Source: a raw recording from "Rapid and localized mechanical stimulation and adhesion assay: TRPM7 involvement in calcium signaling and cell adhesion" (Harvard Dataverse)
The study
The authors vibrate the gel beside cultured human umbilical vein endothelial cells (HUVECs) with a glass probe and image intracellular calcium. One series varies gel coating to alter adhesion (full, low or no fibronectin); another compares TRPM7 siRNA with non-targeting siRNA.

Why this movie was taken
It is one of many recordings made to compare conditions, not one picked as an example. The gel (polyacrylamide, about 20 kPa, 37 °C) is untreated: no crosslinker or fibronectin (NOTREAT, read as the paper's No Fn); no siRNA. Left: DIC. Right: same field, YPet/ECFP ratio of the Cameleon calcium sensor (higher = more calcium); log colours: blue 1.5 or less, cyan 2.0, green 2.7, yellow 3.7, red 5 or more. Brightness follows sensor fluorescence; colour in dim areas is unreliable. Widefield, 40x; pixel size unrecorded (about 0.4 µm, inferred). 17 frames, unevenly spaced: 0, 30, 60, 90, 120, 236, 242, 250, 260, 271, 281, 292, 322, 352, 382, 412, 442 s. The stimulus fell in the unfilmed gap between frames 5 and 6; probe position was not logged. Fluorescence was smoothed and background-subtracted, without bleach or drift correction.

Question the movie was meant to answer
Does the calcium ratio of a cell on an uncoated gel change after the vibration, and if so when, where and by how much?

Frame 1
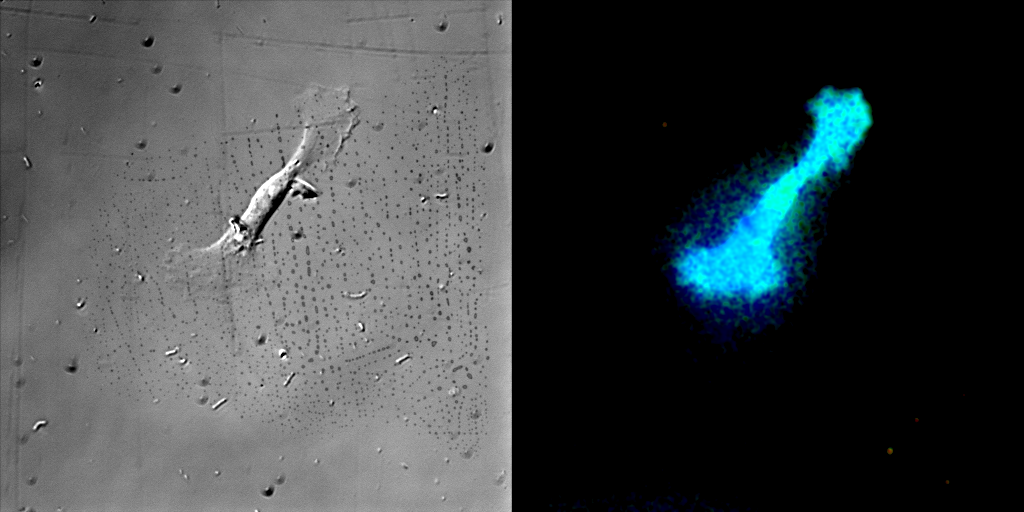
This is a single endothelial cell, which in a vessel would sense the stretch and shear of blood flow. Such cells normally hold cytosolic calcium near 100 nM by pumping it out of the cell and into the ER. Opening plasma-membrane channels or releasing ER stores therefore raises it quickly. Cameleon reports this because calcium-bound calmodulin folds onto its target peptide, bringing ECFP and YPet together and raising their ratio. The experiment tests whether vibration of the gel reaches the calcium machinery, plausibly through integrin adhesions, actin and channels such as TRPM7, when no fibronectin has been attached to the gel.

Before the stimulus, the cell looks quiet. Its ratio is close to 2 nearly everywhere, only slightly higher in the narrow cell body and far lamella than in the broader opposite end. With one frame, these small differences could be noise or sensor and thickness effects, and the dim halo is probably out-of-focus light, so neither shows a calcium gradient.

The cell is not rounded up, as a non-adherent cell would be: DIC shows a thick, elongated body ending in two thin, spread lamellae. It therefore has some hold on the gel, perhaps through serum proteins or matrix it secreted itself, so force transmission may be weakened rather than absent.

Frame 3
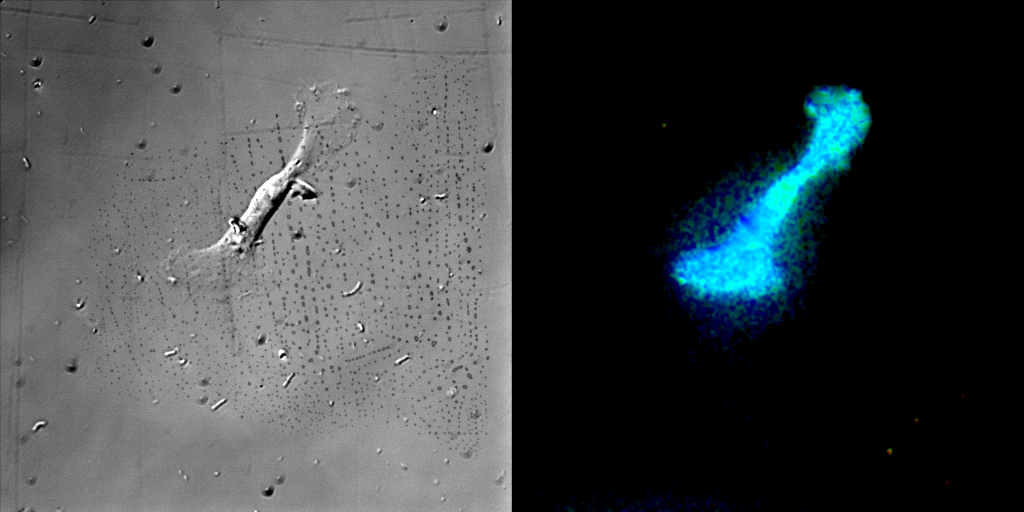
The cell is still holding its calcium at rest while it remodels both lamellae. The Cameleon ratio stays near 1.9 through this third frame (60 s by the recorded schedule), with no spike or travelling wave. The broad end dips about 2% at 30 s and returns fully by 60 s. The dip follows the changing alignment of the two sensor channels, so it is unlikely to be calcium moving.

The slightly higher ratio in the narrow body, with a lower patch beside it, recurs in each frame, so noise alone is unlikely. Thickness, organelles or channel alignment could still explain it without a calcium gradient.

The lamella edges are active. The far lamella reshapes its margin and bulges on one side, and the broad end develops a more sharply folded border as its tip edges outward, while the thick body stays put. Actin polymerization probably drives this ruffling, with weak adhesion letting some of the edge lift; fibroblasts on soft polyacrylamide also ruffle strongly where their edges lack stable adhesions [PMC4167701]. The mottled ratio there is doubtful, because the sheet is thin, dim and moving. So membrane movement alone does not trigger a cell-wide calcium rise here.

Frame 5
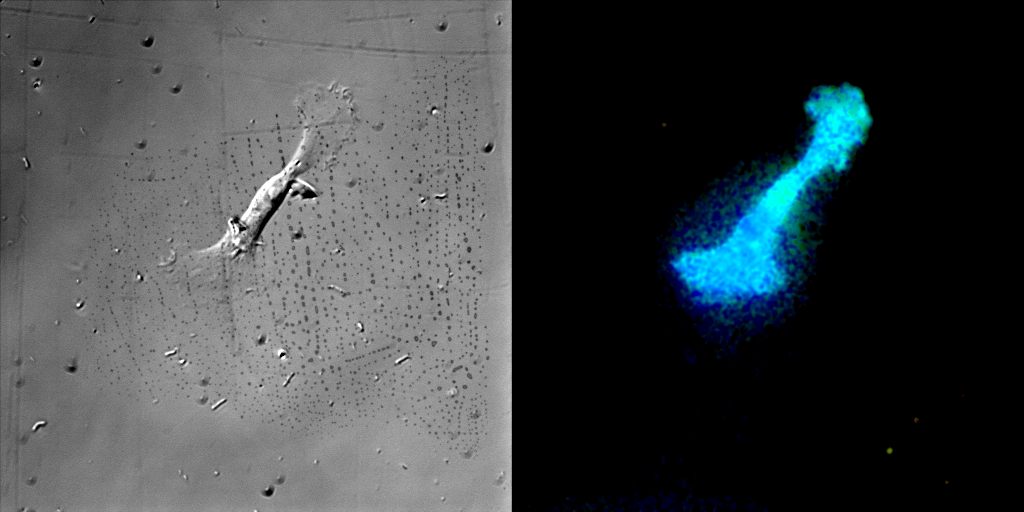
The cell reaches the end of its baseline still at resting calcium. By the recorded schedule this is the 120 s frame, the last before the vibration. The Cameleon ratio remains near 1.9, with no spike or wave, so calcium entry and release appear balanced by pumping, at least at 30 s sampling; a brief transient between frames could be missed.

The broad end reads about 2 to 3% lower in the last two frames, while the narrow body keeps its higher patch. The drop is no larger than the dip at 30 s and again goes with a shift in channel alignment, strongest at 90 s, so I would not call it a calcium fall. Thinning or sensor bleaching could add a little.

The broad end is also spreading: its sensor-filled area has grown about 6% since 0 s and its outer tip continues to creep outward. The far lamella gains a more ruffled margin, and the broad end's edge gathers into a tighter fold near its tip. Actin-driven protrusion with weak attachment probably explains this. The thick body stays put and keeps its width, so any post-stimulus change should be judged region by region against this baseline.

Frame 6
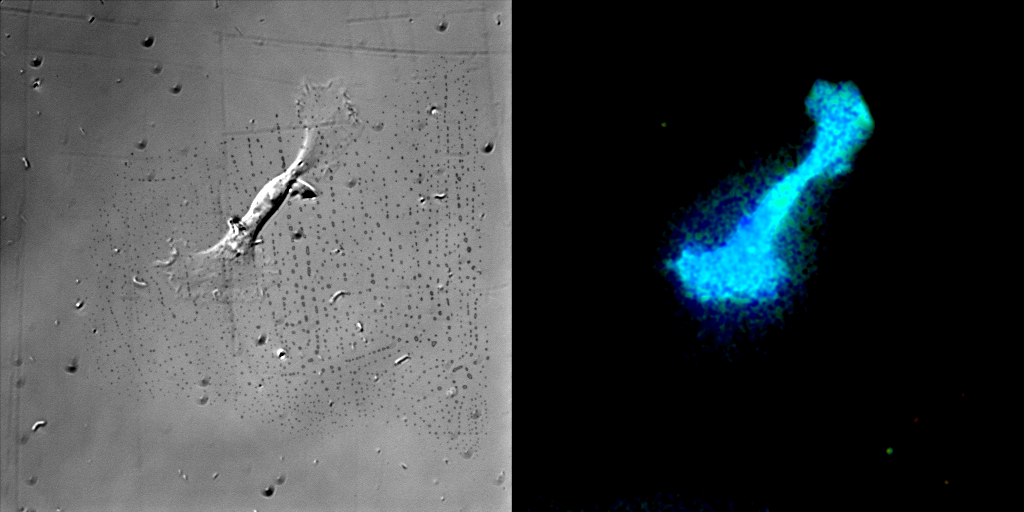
The vibrated cell shows no calcium rise in this first post-stimulus frame, 236 s by the recorded schedule. Its Cameleon ratio stays near 1.9, as at 120 s, with no hot spot that could mark channel opening or the start of a wave; the far lamella reads about 2% lower, which is too little to call in a thin, moving sheet. The gap is for placing the probe, and by the group's protocol imaging resumes right after the vibration [PMC3203865], so a large response should still be under way. In sister recordings this first frame already shows it: a doubled ratio across another uncoated-gel cell, and a strong rise at one edge of two cells on full fibronectin. A transient lasting only seconds, or a delayed response, remains possible.

Something did disturb the gel side of the broad end: loose debris beyond it, in place through the baseline, has been swept away. That fits a probe placed there, though its position was not logged. The cell kept its hold, but its thick body is roughly 4 to 10% narrower along most of its length, more than it varied before. The broad end has spread by about another 6%, its baseline pace, with ruffles outlining its edge, and the far margin is more angular. Deformation by the probe, actomyosin pulling or a focus change could each slim the body. Weak adhesion may have limited force transfer to calcium channels.

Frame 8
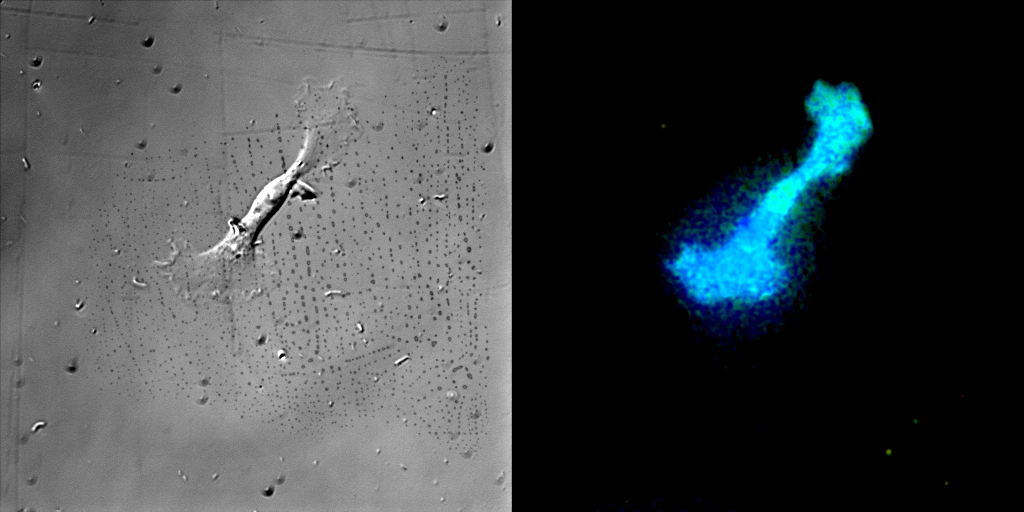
The cell still mounts no calcium response, either cell-wide or local. These frames span only about 14 s by the recorded schedule (236 to 250 s), the window in which responding sister cells show or clear their rises, so a large response to the vibration is now unlikely.

The patch in the narrow body holds steady just above 2, at its baseline level, and the far lamella shifts by only about 1%. The broad end slips from about 1.90 to 1.87, a change that goes with a small shift in channel alignment. No region rises beyond its earlier flicker and no wave crosses the cell, so there is no sign here of channel entry spreading into store release, the sequence proposed for vibrated endothelial cells on fibronectin [PMC3203865].

The thick body holds its place while both lamellae keep ruffling. The broad end's lower margin gathers into brighter folds in DIC, and a fold strengthens at the base of the far lamella. Actin remodelling therefore continues without a detectable calcium signal.

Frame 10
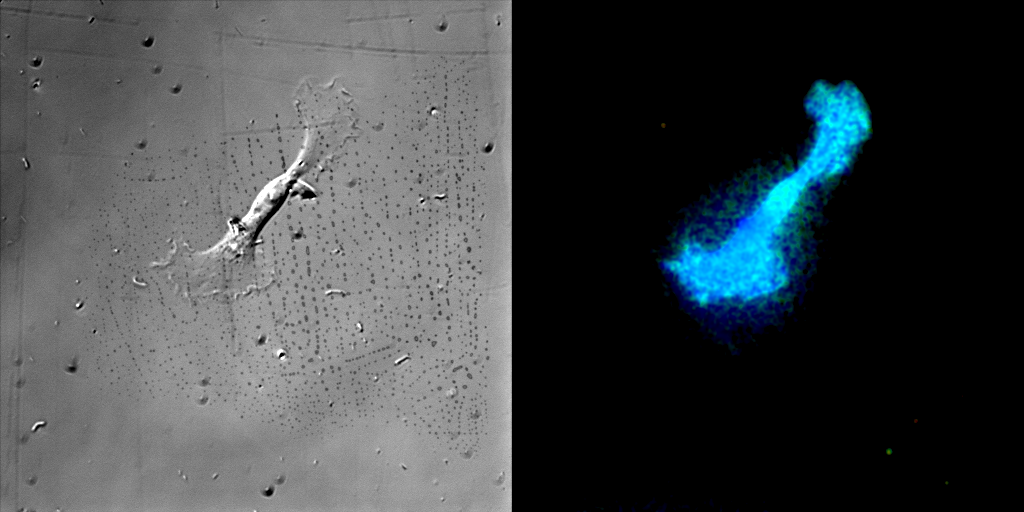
The cell stays near resting calcium. Over about 21 s by the recorded schedule (250 to 271 s), the higher patch in its narrow body slips about 2% in two steps to near 2.0, and the far lamella drifts lower by a similar amount. The broad end stays near 1.86 throughout. These small falls point the opposite way from a stimulated calcium rise. A slight clearance of resting calcium, thinning or unequal bleaching of the two fluorophores could each produce them, and the movie cannot separate these.

Both lamellae remain spread, and by the last frame the broad end's lower margin has joined into a clearer, more continuous ruffle. The thin point already present at its outer tip lengthens by roughly 1.5 µm. Actin-driven protrusion probably contributes, though a slight focus shift could sharpen both edges together. The thick body holds its place, so the cell keeps its grip and continues remodelling without a detectable calcium rise.

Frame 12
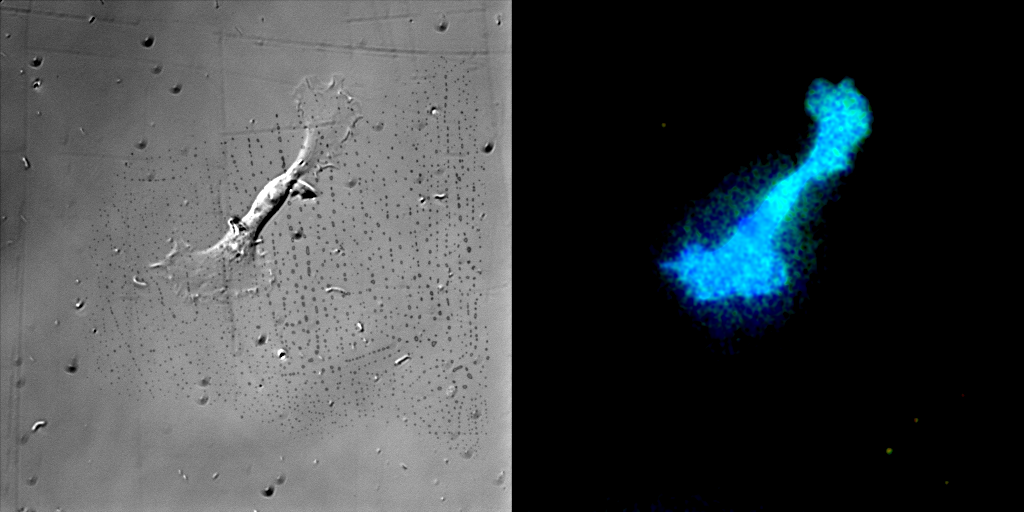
The cell is still holding resting calcium, with no delayed response over these roughly 21 s (271 to 292 s by the recorded schedule). The Cameleon ratio in the broad end dips about 3% at 281 s and nearly recovers, and the far lamella dips and recovers by about 1%. Neither change spreads or lasts, so I see no sign of sustained channel entry or store release.

The low patch beside the narrow body nearly vanishes in the same middle frame, as thin high and low rims appear along opposite cell edges, and then returns. Calcium is unlikely to redistribute that way. A brief misalignment between the two channels, the largest in the movie so far, accounts for the rims and much of the broad-end dip.

The lamellae keep remodelling: the far one's margin breaks into separate folds around a notch, and the broad end's outer point becomes longer and more distinct as its lower margin fragments. Local actin-driven ruffling and partial retraction probably explain this, while the thick body stays anchored.

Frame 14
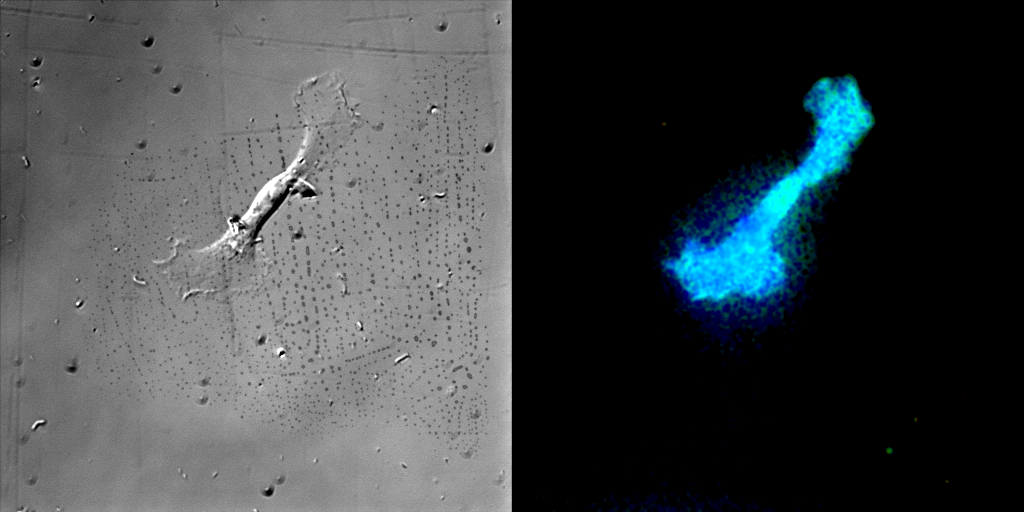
The cell still holds resting calcium, and a delayed response now looks less likely. Over this minute (292 to 352 s by the recorded schedule), the Cameleon ratio stays near 1.9 with no wave. The narrow body's patch edges up about 2%, which only returns it to its baseline level in the same place, so I read it as fluctuation on a standing difference rather than store release. Sampling is back to 30 s, so a brief transient could be missed, but a sustained rise would show.

The far lamella advances its leading edge and pushes its outer side into a blunt corner in the first half-minute and keeps it, while its notched margin becomes more continuous. The broad end's outer point curls into a hook and shortens mainly in the first half-minute, as a fold forms along its lower margin and sharpens in the second. Local actin-driven protrusion and weakly anchored retraction probably coexist here, continuing the baseline behaviour. The far lamella's ratio grows more mottled, more likely from a thin, dim sheet than from calcium microdomains.

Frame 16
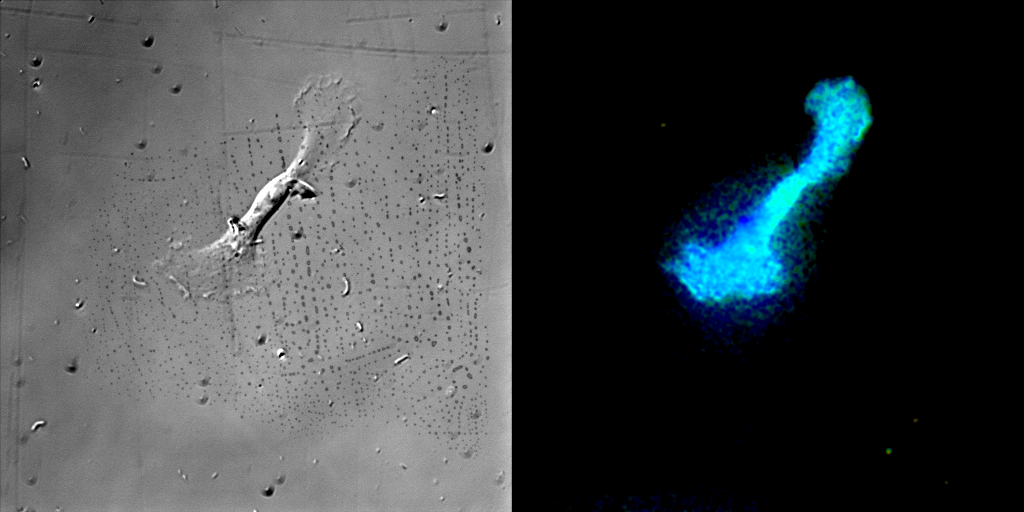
The cell keeps its calcium at rest, now almost three minutes after the first post-vibration frame (352 to 412 s by the recorded schedule). Its broad end dips about 2% in the middle frame and then recovers to about where it began, close to 1.9. The low patch beside the body weakens and then returns darker over the same frames, as it did around 281 s. Both follow shifting channel alignment, so neither shows local calcium handling, and the recovery does not rule out slow bleaching. The narrow body's patch holds just above 2 without spreading.

The far lamella keeps its blunt outer corner for the first half-minute, then rounds it off into a scalloped margin with a long fold on its outer side. The broad end's outer point pulls back slightly and fades in DIC, while a new straight fold rises along its lower outer flank by the last frame. Actin turnover and local retraction probably drive this, though slight refocusing could soften or sharpen the folds. The thick body stays anchored, so remodelling again proceeds without a detectable calcium rise.

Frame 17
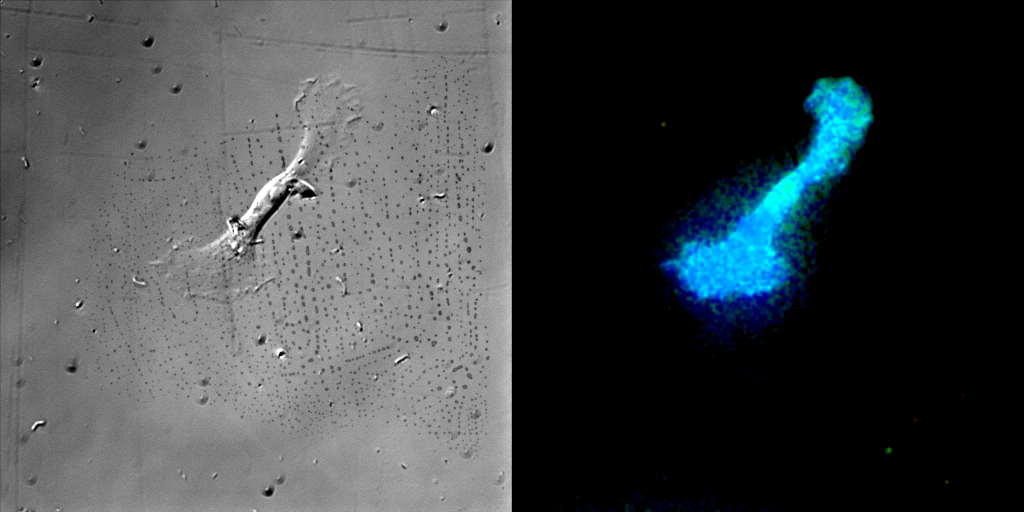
The cell ends the recording at resting calcium, with no delayed response. Over this last 30 s its Cameleon ratio slips about 2% in the broad end and the adjoining body, while the low patch beside the body almost disappears again. These opposite changes come with another shift in channel alignment, so I would not call them calcium clearance.

The far lamella folds into a more jagged margin, while the broad end regains a sharp outer point and a longer fold along its lower edge. Actin-driven ruffling and partial retraction probably continue, as before stimulation.

So this cell shows no detectable calcium change after vibration. Weak adhesion could explain that, but another cell on an uncoated gel in this dataset doubled its ratio and a third rose locally, so lack of coating does not silence every cell. The protocol sets the probe 6 µm from the cell edge, which makes a distant probe unlikely, though its position was not logged. Poor transfer in this particular cell, a transient of a few seconds, or an unresponsive cell remain possible; no later calcium-raising drug tests the last.

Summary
Endothelial cells hold cytosolic calcium low with pumps. In HUVECs on fibronectin gels, vibration raises it through stretch-activated entry followed by IP3-driven ER release, helped by actin and myosin [PMC3203865]. Cameleon reports a rise as a higher YPet/ECFP ratio.

Times follow the recorded schedule. This cell stayed at resting calcium, ratio about 1.9, during baseline (0–120 s) and from 236 to 442 s, with no spike, wave or lasting rise. The ratio ends about 2% below baseline; unequal bleaching of the two fluorophores, thickness or a tiny calcium decrease could contribute. Most frame-to-frame flicker in the broad end and in the low patch beside the body follows shifting channel alignment. A slightly higher patch persisted in the narrow body.

Both lamellae ruffled and reshaped before and after stimulation, and the broad end spread about 12% by 236 s before its area levelled off. Across the unfilmed gap the thick body became roughly 4 to 10% narrower along most of its length and stayed slimmer, while loose debris beyond the broad end was cleared. So the cell was active, attached and probably mechanically disturbed, although its calcium stayed quiet.

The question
No post-vibration calcium rise is visible anywhere in the cell. The frames at 236, 242 and 250 s stay near the 120 s ratio, and no local change from 236 to 442 s exceeds baseline flicker, a few percent for small spots.

The movie answers the question for this cell: no response larger than that is seen. The gap was for placing the probe, and imaging resumes right after vibration in this protocol [PMC3203865], so only a transient of a few seconds is likely to be hidden. Sister recordings show rises in the first post-stimulus frame: cell-wide in one uncoated cell (ratio 1.8 to 3.7, largely recovered 16 s later) and local in another, and at one edge of two fully coated cells. The silence is therefore one outcome on uncoated gel, not the rule. It cannot show that missing fibronectin was the cause, since the probe position was not logged and this cell's responsiveness was not tested.

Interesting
1. Both lamellae end about 4 µm (by the inferred scale) farther from the body than at 0 s, despite local retractions, while the body slims. The cell may be spreading in two directions on adhesion proteins it acquired itself, with the body flattening or being pulled thinner. Much of the slimming fell in the gap, so the probe could have contributed. Confidence is moderate: edges depend on focus and sensor brightness. Paxillin and fibronectin staining, with edge tracking in unvibrated cells, could test this.

2. Ruffling continues without a detectable calcium rise. In U2OS cells the calcium entry proteins STIM1 and ORAI1 promote ruffling [PMC5428229], so local entry too small or shallow for this sensor could still contribute here. I am confident about the ruffling, less about independence from calcium. Faster membrane-targeted calcium imaging, with calcium chelation and Rac or Arp2/3 inhibition, could test it.

3. The low-ratio patch lies near a refractile cluster at the body's broad-end side. Its coming and going fits channel misalignment, but a weaker low region persists beneath that. The cluster could be attached debris or cell material disturbing the optics, rather than a low-calcium domain. Confidence is moderate for the alignment effect, low for the cluster. Separate-channel images, confocal sections and a calcium-insensitive YPet/ECFP control could distinguish these.

